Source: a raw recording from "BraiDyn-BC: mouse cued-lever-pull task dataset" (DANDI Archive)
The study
The collection links wide-field calcium imaging of the mouse dorsal cortex to behaviour while head-fixed, water-restricted mice learn over 15 sessions to pull a lever after a tone for water. The same mice were also imaged at rest and during sensory stimulation under anaesthesia.

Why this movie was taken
It is a resting-state recording after training day 7, with the mouse awake and satiated; no tones or rewards, lever free to pull. Male VGluT1-Cre::Ai162, 110 days old; GCaMP6s in excitatory neurons reports population calcium, not single cells, through intact skull. Olfactory bulbs top, visual cortex bottom, left hemisphere left. Left panel: blue-excited fluorescence, fixed contrast. Right: blue minus violet dF/F against each pixel's 25th percentile, -3.3% (black) to +25.8% (white); some blood-flow signal may remain on vessels. The clip is an excerpt, 0-59.4 s, 199 frames about 0.3 s apart, each averaging 9 raw frames, so faster changes are blurred. Scale not recorded. Lever pulls: 4.1, 20.8-21.7, 36.8, 38.0-38.3, 43.8, 46.6, 48.7 s, then repeatedly from 50.5 to 59.0 s; no licks detected. Load-sensor body movement (1 = session average) was about 2 at 20-24 s and highest, about 5, at 52-56 s.

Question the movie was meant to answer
Where and when does cortical activity change in an awake mouse without cues or rewards, and does it relate to spontaneous movement?

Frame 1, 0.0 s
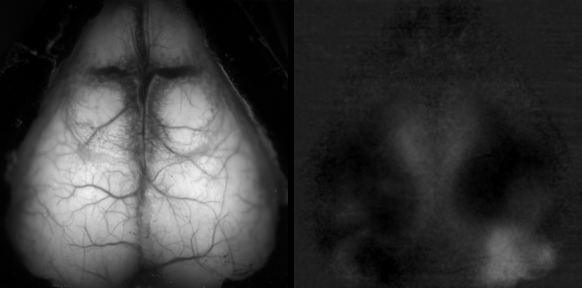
Glutamatergic neurons across both hemispheres of the dorsal cortex form a sheet of linked areas: frontal motor areas that help plan and drive movement, somatosensory cortex lateral and behind them, retrosplenial cortex along the posterior midline, and visual cortex at the back. Thalamic input, local recurrent excitation and callosal axons couple these areas, and arousal-related neuromodulators set their excitability. When the neurons fire, calcium enters and GCaMP6s brightens, decaying over roughly a second, so each patch pools spikes and neuropil signal from many cells. With no tone or reward, and a mouse that is no longer thirsty, the recording asks which activity the cortex generates by itself and which accompanies spontaneous movement.

At this moment the cortex is mostly quiet but not uniform. Right visual cortex is the most active region, with a broad patch and a smaller lateral focus, probably primary and higher visual areas, while its left counterpart stays near baseline. That asymmetry could reflect input from the left eye's field or a local spontaneous event; one frame cannot decide. Medial frontal cortex, probably secondary motor, is weakly and bilaterally raised, while the somatosensory areas are at or below their low baseline. No lever pull is recorded until 4.1 s, so the visual activity does not accompany one.

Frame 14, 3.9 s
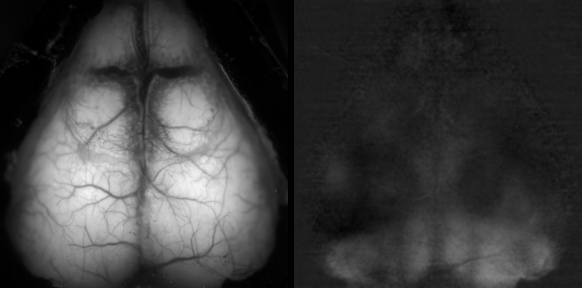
Over these four seconds the cortex moves through brief, local activations, then recruits visual cortex and, just after it, posterior retrosplenial cortex in both hemispheres. The right visual event loses most of its signal in 0.3 s and is below baseline by 0.6 s. That is faster than GCaMP6s usually decays, so firing had probably stopped before the clip began and absorbing blood may have deepened the fall. Weaker activity then appears in left visual cortex, in a right lateral somatosensory patch at 0.6 s, and in a left somatosensory patch at 1.8-2.7 s, while the medial frontal signal fades below baseline. These patches rise in different places with no clear travelling front, as expected if each area is driven partly by its own thalamic and recurrent input. The olfactory bulbs flash together at 2.1 s for about one frame, perhaps a sniff or a blood-flow residue.

At 3.6 s visual cortex on both sides jumps to about 7-9%; retrosplenial cortex follows at 3.9 s, when the left visual signal is already falling. This order fits visual-retrosplenial connections, although a shared arousal change or visual input to both eyes could start it. The lever pull at 4.1 s is close enough to suggest a link, but motor cortex stays weak, so this is not an obvious motor command.

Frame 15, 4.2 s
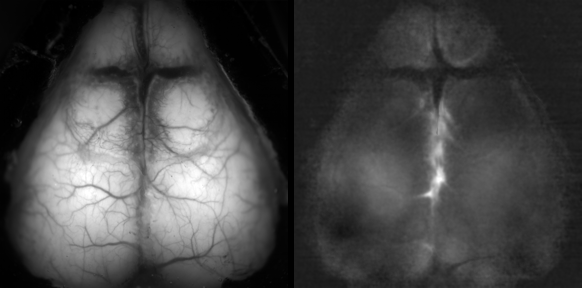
As the mouse pulls the lever at 4.1 s, nearly the whole dorsal surface brightens, most in the somatosensory areas, while visual cortex loses its lead. A diffuse patch rises in each hemisphere, stronger on the left, over what are probably the limb and trunk areas. Touch and proprioceptive input from the moving limbs, relayed through thalamus, or a body-wide postural adjustment could drive this. Frontal cortex and the olfactory bulbs rise weakly (about 2-5%) without a focus. Right visual cortex falls from about 8 to 3%, whereas retrosplenial cortex largely holds its signal.

The strongest change is probably not neuronal. It follows the superior sagittal sinus and the veins entering it, where raw fluorescence jumps by about a third in 0.3 s, while the sinus farther forward turns dark. Excitatory neurons are not arranged along veins. The vessels show no sideways shift, so a movement-related change in venous blood, or movement of the brain toward or away from the skull, incompletely removed by the violet subtraction, fits better. The same disturbance may exaggerate the visual decline, which is fast for GCaMP6s, so the somatosensory rise also needs confirmation in later frames.

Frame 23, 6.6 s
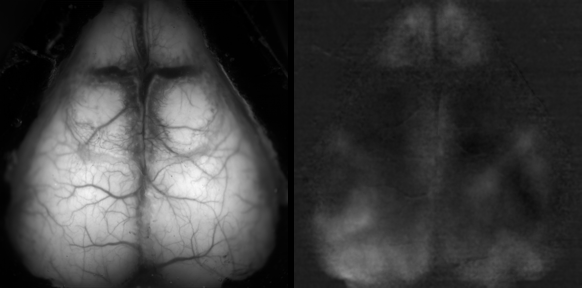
The somatosensory cortex of both hemispheres responds just after the lever pull, then activity passes back to visual areas, mainly on the left. The rise that was doubtful at 4.2 s strengthens by 4.5 s as the venous signal collapses, then fades over about 2 s, as expected of GCaMP6s after a burst of firing. It forms mirror-image bands, probably limb and trunk areas, around a quieter lateral zone that may be the barrel field. Sensory feedback from moving limbs and posture fits. Frontal motor cortex is raised only weakly on both sides at 4.5 s (about 3%) and falls to or below baseline by 5.4 s, through reduced firing or residual blood signal.

The olfactory bulbs also brighten together, strongest near 5.1 s. Mitral and tufted cells express VGluT1, so a bout of sniffing could explain this, but breathing was not reported.

From 5.7 s, left visual cortex and a band in front of it, probably higher visual areas, rise, peaking near 6.3 s; the right is weaker. No pull accompanies this, so visual input or internal drive is likelier.

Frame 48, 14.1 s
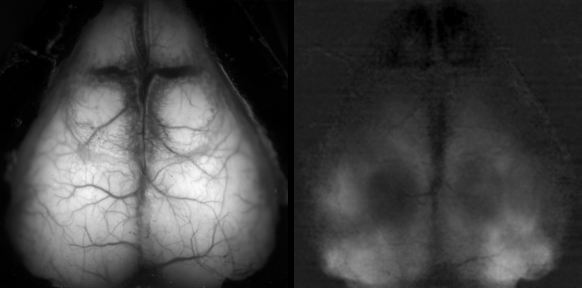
With the lever untouched and the load sensor low (about half the session average), frontal and visual cortex become active in turn, so neither event needs a pull. As the left visual event fades after a second peak at 7.2 s, small foci remain in lateral somatosensory cortex on both sides until 7.8 s. Two mirror-image patches in anterior frontal cortex, probably secondary motor, build from 7.5 s, are clearest at 9.0-9.6 s, when visual cortex is also weakly active, and are mostly gone by 10.2 s. Callosal coupling or shared thalamic drive could explain the symmetry. An unrecorded facial movement remains possible.

The somatosensory dip at 7.8-9.6 s could be reduced firing, or residual absorption from blood recruited by the earlier response; the sinus is dark too.

Left visual cortex then rises from 10.5 s, peaks at 11.1 s, dips and climbs again to its highest level at 13.8 s. Right visual cortex stays near baseline until about 13.2 s and matches the left by 14.1 s, with a left lateral somatosensory patch, probably barrel field, and weaker medial activity. Callosal conduction takes only milliseconds, so the right side's delay of over 2 s suggests partly separate drives. The right bulb brightens alone at 9.0-9.9 s, which shared sniffing does not readily explain.

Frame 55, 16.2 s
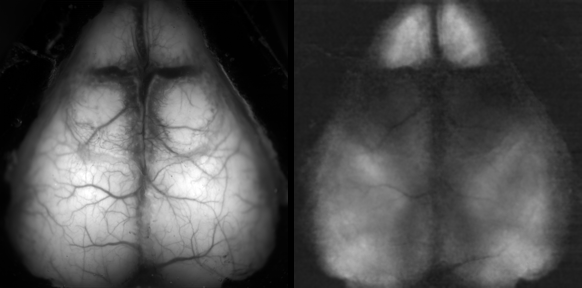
Without a lever pull, the cortex switches from local activity to a broad somatosensory response in both hemispheres, resembling the one after the 4.1 s pull. First the visual event fades, while the left lateral patch, probably barrel cortex, and smaller right posterolateral foci persist to 15.0 s. By 15.6 s, limb, trunk and lateral somatosensory areas rise on both sides. A left focus, probably forelimb cortex, strengthens by 15.9 s, and visual cortex rises again.

The mouse did move: the load sensor averages about 1.2 over 14-16 s, up from 0.4 in the two seconds before. The brief sinus artefact at 15.3-15.6 s repeats the one seen with the pull, so body movement without a pull, with sensory feedback and arousal, probably drives the cortex. Frontal motor areas rise only modestly (about 3-6%, against 10-14% in limb cortex) and without a focus.

The olfactory bulbs begin recovering from their dip by 14.7 s, before the broad response, and reach about 14% at 16.2 s, level with visual cortex. Sniffing that accompanies arousal could explain this symmetrical rise, although blood-flow residue may contribute.

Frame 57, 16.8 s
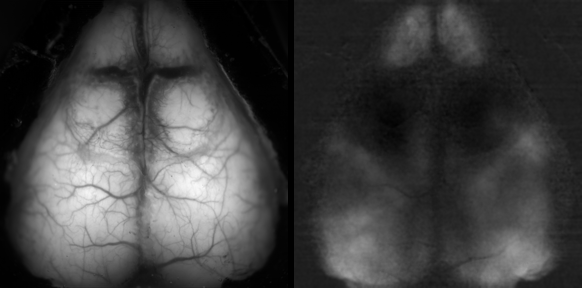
The broad somatosensory response is ending, and activity narrows to visual cortex on both sides, much the same order as after the 4.1 s pull. The left focus, probably forelimb cortex, fades sharply by 16.5 s and leaves only a weak oblique band. On the right, a small anterolateral somatosensory patch, possibly the face or mouth area, stands out by 16.8 s as the tissue around it dims; its left counterpart is weaker and fading. This uneven persistence suggests separate local or thalamic drive.

Frontal motor cortex loses its modest rise and falls below its low baseline in both hemispheres, deepest in mirror-image patches. Reduced excitatory firing could contribute. However, frontal cortex, somatosensory cortex and the olfactory bulbs all dim within 0.6 s, which is quick for GCaMP6s decay alone. Incoming blood absorbing light, incompletely corrected, probably adds to the fall. Visual cortex largely resists it, which suggests its neurons are still firing, though slow calcium decay may also help.

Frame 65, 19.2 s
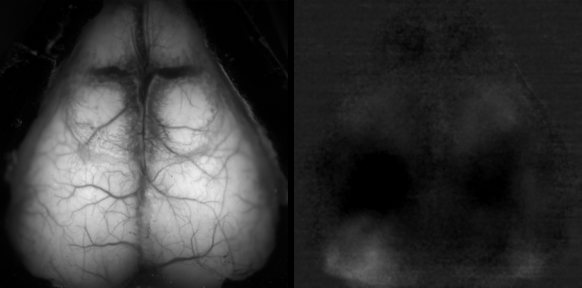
The somatosensory response gives way to a deep bilateral trough, while visual cortex settles and then becomes active again mainly on the left. The olfactory bulbs lose most of their signal by 17.1 s, apart from a brief weak rise at 18.6 s, and the right anterolateral patch largely fades by 17.7 s. Left visual cortex doubles between 18.0 and 18.6 s, so new firing is likelier than slow GCaMP6s decay.

Limb and trunk cortex falls from slightly above baseline at 18.3 s to below it at 18.9 s and deepens by 19.2 s, most on the left, where the earlier response was strong. Blood recruited by that activity could absorb light here, as suspected at 7.8-9.6 s. But the fall takes only 0.6 s, and the right side had also dipped at 17.4-17.7 s and recovered by 18.3 s, too quick for a slow vascular response alone, so reduced firing probably contributes.

Frontal cortex recovers from its dip, with weak bilateral anterolateral patches by 18.9 s, stronger on the right. Body movement is below the session average, so these patches do not reflect a large movement.

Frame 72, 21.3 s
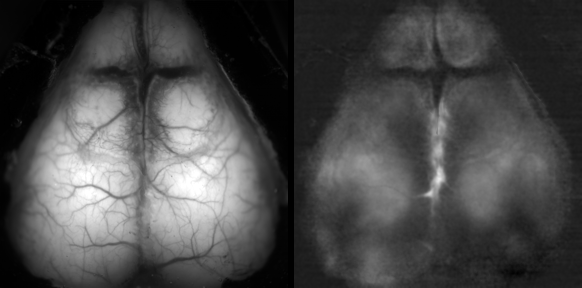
The cortex repeats its earlier sequence, with bilateral visual activity giving way to a broad somatosensory response as the mouse moves and pulls the lever (20.8-21.7 s). Frontal patches, probably secondary motor, strengthen by 19.5 s. By 19.8 s right visual cortex has joined the left, medial frontal cortex is up, mainly on the right (6%), and limb and trunk cortex is still deeply low on the left but only partly so on the right. Visual cortex also became active on both sides before the 4.1 s pull and the 15.6 s event, so a rise in arousal may precede movement. The frontal rise could be preparation, but similar patches at 9.0 s led to no pull.

By 20.4 s both the peaks and the trough have flattened to near baseline. That is fast for GCaMP6s decay, so blood may contribute. The sinus artefact and olfactory bulbs rise from 20.7 s, then limb, trunk and lateral somatosensory bands strengthen through 21.3 s during the pull, consistent with sensory feedback. Frontal cortex now rises with them, from about 2 to 6% anterolaterally between 21.0 and 21.3 s. This is broad rather than focal, but it allows motor recruitment during sustained pulling.

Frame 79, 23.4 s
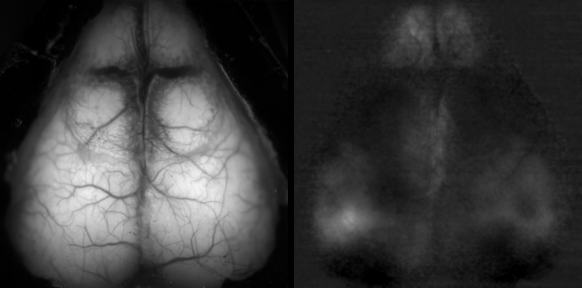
The limb and trunk cortex of both hemispheres reaches its peak around 21.9-22.2 s, just after the pull ends at 21.7 s, then falls steeply by 23.1 s. The right side is slightly stronger, with a band running forward and outward, probably toward forelimb cortex. Mice in this study pull with the right forepaw, which projects to the left cortex, and body movement stays raised until about 24 s, so feedback from more than the lever arm probably drives the peak. The sinus artefact weakens as the somatosensory signal grows, which supports a neuronal response.

Unlike after the 4.1 s pull, activity does not pass back to primary visual cortex, which sinks below baseline on both sides. Instead a left posterolateral patch, perhaps posterior barrel or higher visual cortex, dips at 23.1 s and regains strength by 23.4 s while its surroundings dim, suggesting renewed local firing; the right counterpart is weaker.

Frontal cortex takes part: anterolateral areas peak near 7% at 21.6 s, late in the pull, and medial areas stay at 4-7% to 22.8 s before fading. This broad rise could be motor recruitment, but spread light and blood may add to it. The olfactory bulbs peak at 22.5 s, after the somatosensory areas, and lose most of their signal by 23.4 s.

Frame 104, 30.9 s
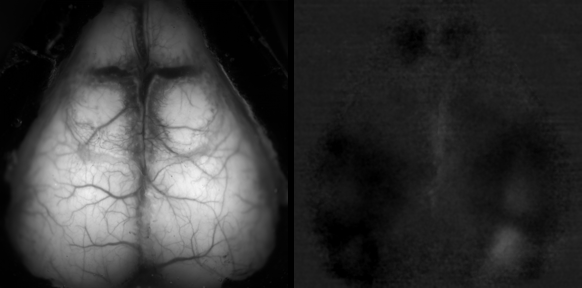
Without any lever pull, the cortex again runs through a frontal phase, a moderate somatosensory response and a trough, so the lever is not needed for this sequence. As the left posterolateral patch weakens, mirror-image anterolateral frontal patches appear by 24.6 s and strengthen to about 6% at 26.7 s, with bands trailing toward what are probably face and mouth areas. Posterolateral patches on both sides are active too, so distant areas rise together, perhaps through corticocortical or shared thalamic drive. Right visual cortex also reaches about 6% at 26.4-28 s while the left lies below baseline. A facial movement is possible, though no licks were detected and body movement is low.

From 27.3 s a right lateral somatosensory patch, perhaps barrel cortex, strengthens as the frontal patches fade, and by 28.2-28.5 s limb and trunk areas join on both sides. The load sensor rises to 1.3 over 28-30 s and the sinus artefact returns at 28.2 s, so movement without a pull probably drives this. The olfactory bulbs, dark at 25.8 s, brighten together with it, as in earlier episodes; sniffing remains a guess.

By 29.7 s only small posterolateral foci remain. At 30.9 s somatosensory cortex lies in a bilateral trough, while right visual cortex is active and left is low, so the two visual cortices can act separately.

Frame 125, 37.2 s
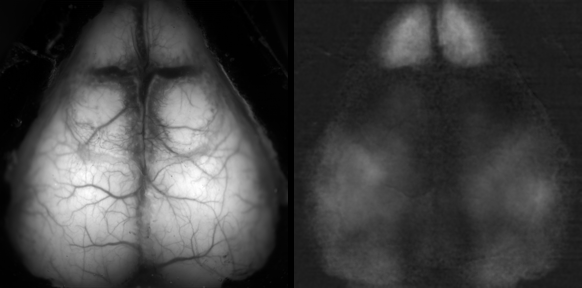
The cortex again moves from frontal to visual activity, then gives a bilateral somatosensory response around the 36.8 s pull. A diffuse medial rise at 31.8 s comes with the sinus artefact, so it may be partly vascular. By 33.0 s anterolateral frontal patches and bands toward probable face areas are active with visual cortex on both sides, while limb and trunk cortex is low. The frontal pattern repeats that of 24-27 s, but its partners differ: then posterolateral patches and right visual cortex were active and limb-trunk cortex was not low.

By 35.1 s left medial visual cortex is active while the right is below baseline, reversing 30.9 s. The left focus is fading and the right rising when the mouse pulls, so this pull follows no sudden bilateral visual event, which weakens my idea that such activation precedes movement.

Small paired somatosensory foci, probably limb areas, are present at 36.0 s, before the pull; small limb adjustments or preparation could explain them. By 37.2 s activity spreads around them, with lateral patches on both sides, perhaps barrel cortex, consistent with sensory feedback. The olfactory bulbs rise weakly before the pull and strongly after, while frontal cortex shows no strong motor focus.

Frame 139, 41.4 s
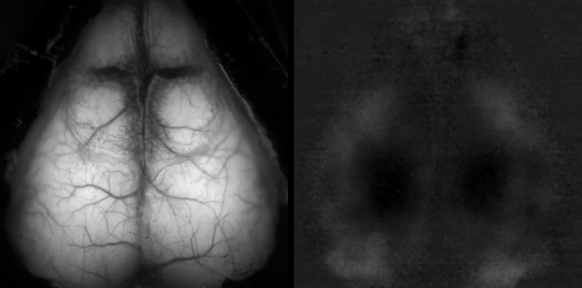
The second lever pull (38.0-38.3 s) renews the somatosensory response, which then gives way to the opposing frontal-visual pattern. The first response has partly faded and the olfactory bulbs have dimmed by 37.8 s, while right visual cortex is strongly active and the sinus artefact returns. By 38.7 s limb and trunk cortex is strong in both hemispheres and the bulbs have recovered, so closely spaced movements probably drive separate bursts of sensory feedback.

By 39.9 s this response has collapsed, and mirror-image anterolateral frontal patches appear, with bands toward probable face areas. Left visual cortex, deeply low at 39.9 s, is active by 40.8 s, a recovery that suggests new firing. At 41.4 s both visual cortices and the frontal bands are active around a deep limb-trunk trough, as at 33.0 s. The trough forms within 0.6 s from near baseline, so reduced firing probably adds to any delayed blood absorption. Frontal activity here follows the pull, so it need not mean preparation.

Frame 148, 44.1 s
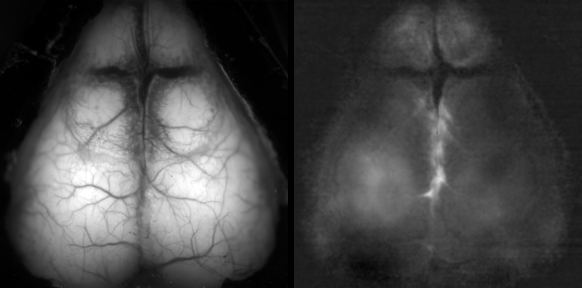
The left limb and trunk cortex responds strongly just after the 43.8 s pull, while its right counterpart rises about half as much. The response starts from a quiet cortex. The frontal-visual pattern dissolves by 42.0 s as the limb-trunk trough fills, leaving posterolateral bands on both sides, probably barrel or higher visual areas. The olfactory bulbs brighten at 42.3 s with a weak rise across much of the cortex, and by 43.2 s most of the cortex is low again.

The left patch is faint at 43.8 s and strong at 44.1 s, a rise GCaMP6s can follow, so sensory feedback remains likely. Its left bias suits input from the right forelimb, which mice in this study use on the lever, but the 20.8 s pull favoured the right hemisphere, so the balance probably varies with posture. The sinus artefact returns with the pull, but its midline position cannot explain the broad left patch.

Left visual cortex is already low at 43.5 s and stays low, with no clear visual activation just before this pull. This further weakens my idea that visual activity reliably precedes movement. Medial frontal cortex rises to about 5% on both sides, diffusely and without a strong focus.

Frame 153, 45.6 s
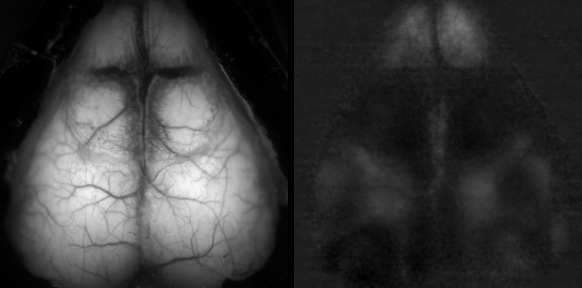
The somatosensory response to the 43.8 s pull becomes fully bilateral, peaks about 0.6-0.9 s after the pull and then fades. The right limb and trunk cortex, weaker at 44.1 s, strengthens through 44.7 s, so the bias I described was mostly an early left lead. Earlier or stronger input from the right limbs, followed by postural feedback from both sides, could explain this; a callosal delay of milliseconds could not. Within the left patch, an oblique anterolateral focus, probably forelimb cortex, stands out from 44.4 s.

The sinus artefact shrinks while the right patch grows, again favouring a neuronal source. Frontal cortex rises with the response, medially to about 5% and anterolaterally to 3-4% at 44.4-44.7 s, broad and without a focus. By 45.6 s it has darkened on both sides, and absorbing blood may deepen that decline. The right response has by then narrowed to a medial patch and a thin rim around a dark lateral zone, possibly the barrel field.

A small right visual patch is active from 44.4 s while left visual cortex stays low. The olfactory bulbs stay near their peak from 44.4 to 45.3 s and outlast the somatosensory peak.

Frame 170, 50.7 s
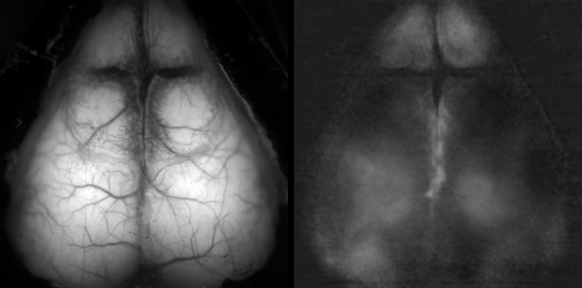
The limb and trunk cortex of both hemispheres responds around each of three pulls (46.6, 48.7 and from 50.5 s), falling back between them, so sensory feedback appears to be renewed with each movement. After the first, both sides peak at 46.8-47.1 s and are still raised at 47.4 s, when the sinus artefact has faded, favouring neuronal firing. By 48.0 and again by 49.8 s, only small paired medial foci remain, probably hindlimb or trunk cortex. At 46.5, 48.9 and 50.4 s the patches are already up at or near the time of the pull, so some activity probably began with earlier limb or postural movement, and the venous disturbance may add to it, as the sinus artefact is strong by 50.4 s.

Visual cortex follows its own course: a right focus peaks near 48.0 s while the left is deeply low, then the left rises from 49.8 s to its peak near 50.4 s, just as the run of pulls starts. The olfactory bulbs brighten at 47.1, 49.5 and 50.7 s, each time after the cortex begins to rise. Medial frontal cortex rises diffusely to about 4% at 46.8 s, and dark lateral patches appear at 49.8 s, with no focal motor response.

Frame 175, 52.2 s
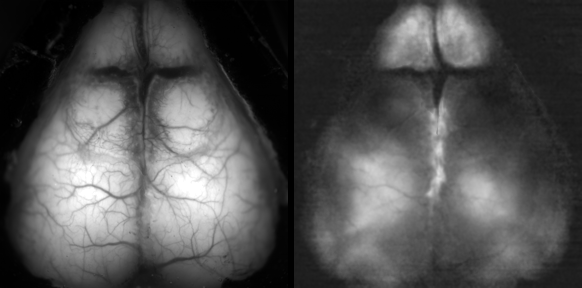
The limb and trunk cortex of both hemispheres now builds activity instead of falling back as it did after single pulls, as the mouse pulls repeatedly and enters its strongest body movement (from about 52 s). The rise slows between 51.3 and 51.9 s, then takes its largest step at 52.2 s. Sensory feedback arriving before GCaMP6s has decayed would sum this way, and arousal may add gain. The left response is broader and reaches probable forelimb cortex, while the right stays a compact medial patch with a posterolateral tail.

The raw fluorescence of these areas also rises, by 12-13%, and veins crossing the patches stay dark, which favours neuronal tissue as the source. The sinus artefact persists and strengthens, as expected if movement continues.

Posterolateral and visual cortex becomes more bilateral as the right joins and the left visual focus loses its prominence. The olfactory bulbs climb steadily, possibly with sniffing. Lateral frontal cortex stays low, but medial frontal cortex climbs steadily on both sides, from 3-4 to 7-8%, which may be motor recruitment during repeated pulling, or light and blood signal spread from its active neighbours.

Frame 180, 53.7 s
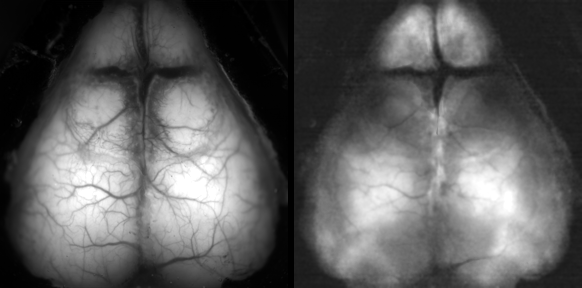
The right limb and trunk cortex now catches up with and overtakes the left, as repeated pulling coincides with the session's strongest body movement. The compact right patch widens forward and outward by 52.8 s, probably into forelimb cortex, then strengthens again at 53.7 s, most at its posterolateral edge, perhaps trunk or posterior parietal cortex. The left rises less, so the earlier left lead has reversed; changing limb use or posture could alter the balance of sensory feedback.

From 53.1 s the right hemisphere also recruits a narrow band running back along the lateral edge of visual cortex, probably higher visual areas, while a left band strengthens by 53.7 s. The medial visual cortex stays weaker, so this is not uniform visual activation.

The sinus artefact eases only slightly from its 52.5 s peak and stays strong while these patches grow, so vascular change and neuronal firing probably coexist here. Medial frontal cortex keeps climbing, to about 11-14% at 53.7 s, when activity rises across much of the cortex. Added arousal or motor recruitment could explain this, but scattered light can spread widefield fluorescence over millimetres (PMC7647397), so some may come from the limb areas. The olfactory bulbs hold a plateau.

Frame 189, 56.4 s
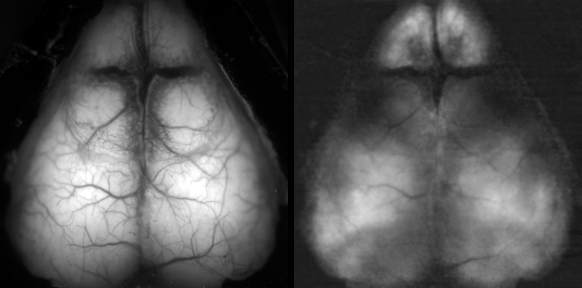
The limb and trunk response reaches its maximum at 54.6-54.9 s, then declines in both hemispheres although the mouse keeps pulling. The left patch surges by 54.6 s and draws level with or slightly above the right, so the balance between hemispheres keeps shifting, perhaps with alternating limb or postural input. Both patches weaken by 55.5 s, before the strongest movement ends at about 56 s. Sensory adaptation, changing limb movement or blood recruited by sustained firing could explain this; pulling alone does not set the response size.

As the medial patches fade, posterolateral cortex holds its activity. By 56.4 s each hemisphere has a band running from trunk cortex toward its lateral edge, probably through posterior barrel and neighbouring association areas, so whisking may contribute. Medial visual cortex stays weaker.

The sinus artefact is strong at 54.6-54.9 s and flickers back at 55.8 s, so venous or in-depth displacement signal may inflate these peaks. Frontal cortex peaks with the limb areas, at about 15% medially and 5% laterally, and falls by about half medially as they decline. This links medial motor cortex to the movement, although spread light and blood could contribute and no sharp focus forms. The central parts of the olfactory bulbs dim from 55.5 s.

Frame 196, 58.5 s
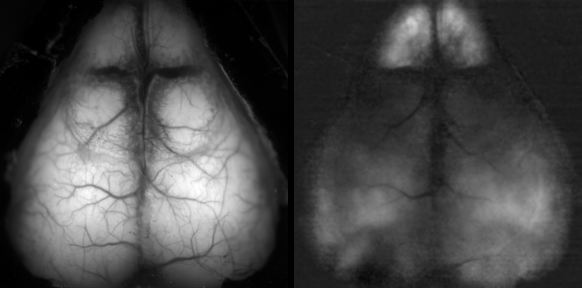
The somatosensory response rallies briefly at 57.0-57.6 s and then subsides across both hemispheres, although lever pulls continue until 59.0 s. The right limb, trunk and posterolateral areas broaden and right visual cortex joins them, while the left gains less, so the balance swings right once more. Medial frontal cortex rallies too, to about 11%. The sinus artefact surges at 57.0-57.3 s and has halved by 57.6 s, when the right side is still near its maximum, so renewed firing there is likely, though part of the onset may be vascular.

From 57.9 s both sides decline, the left faster. By 58.5 s the right keeps a posterolateral band and visual activity, while left medial visual cortex falls very low. Weaker body movement after 56 s, and so less sensory feedback and arousal, could explain the decline better than the pulls. By 58.2 s the sinus is darker than its surroundings and frontal cortex dims too, so blood absorption probably deepens it.

The centres of the olfactory bulbs recover and the bulbs peak near 57.9 s as the cortex declines, so bulb and cortical signals can separate.

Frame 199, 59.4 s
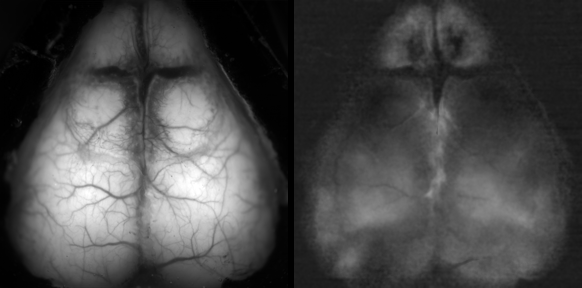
The somatosensory response keeps fading through the end of the last recorded pulls (59.0 s), then limb and trunk cortex of both hemispheres brightens again by 59.4 s, with bands running toward the posterolateral areas. Late sensory feedback or another small movement could drive this. However, the sinus artefact surges in the same 0.3 s, and left medial visual cortex jumps from very low to near its neighbours, so blood or in-depth displacement probably contributes and no later frame can confirm firing. Medial frontal cortex rises weakly with it, while lateral frontal cortex stays dark.

The olfactory bulbs lose most of their signal between 58.5 and 58.8 s, their centres falling below baseline, then partly recover. That is far faster than GCaMP6s usually decays, so the bulb signal is weak evidence of sniffing.

Overall, broad limb-trunk responses accompany the pulls and also the two clear rises in body movement without pulls, near 15.6 and 28.5 s, which suggests a link to movement generally. Medial frontal cortex follows them at lower strength, while anterolateral frontal and visual activity comes and goes more independently.

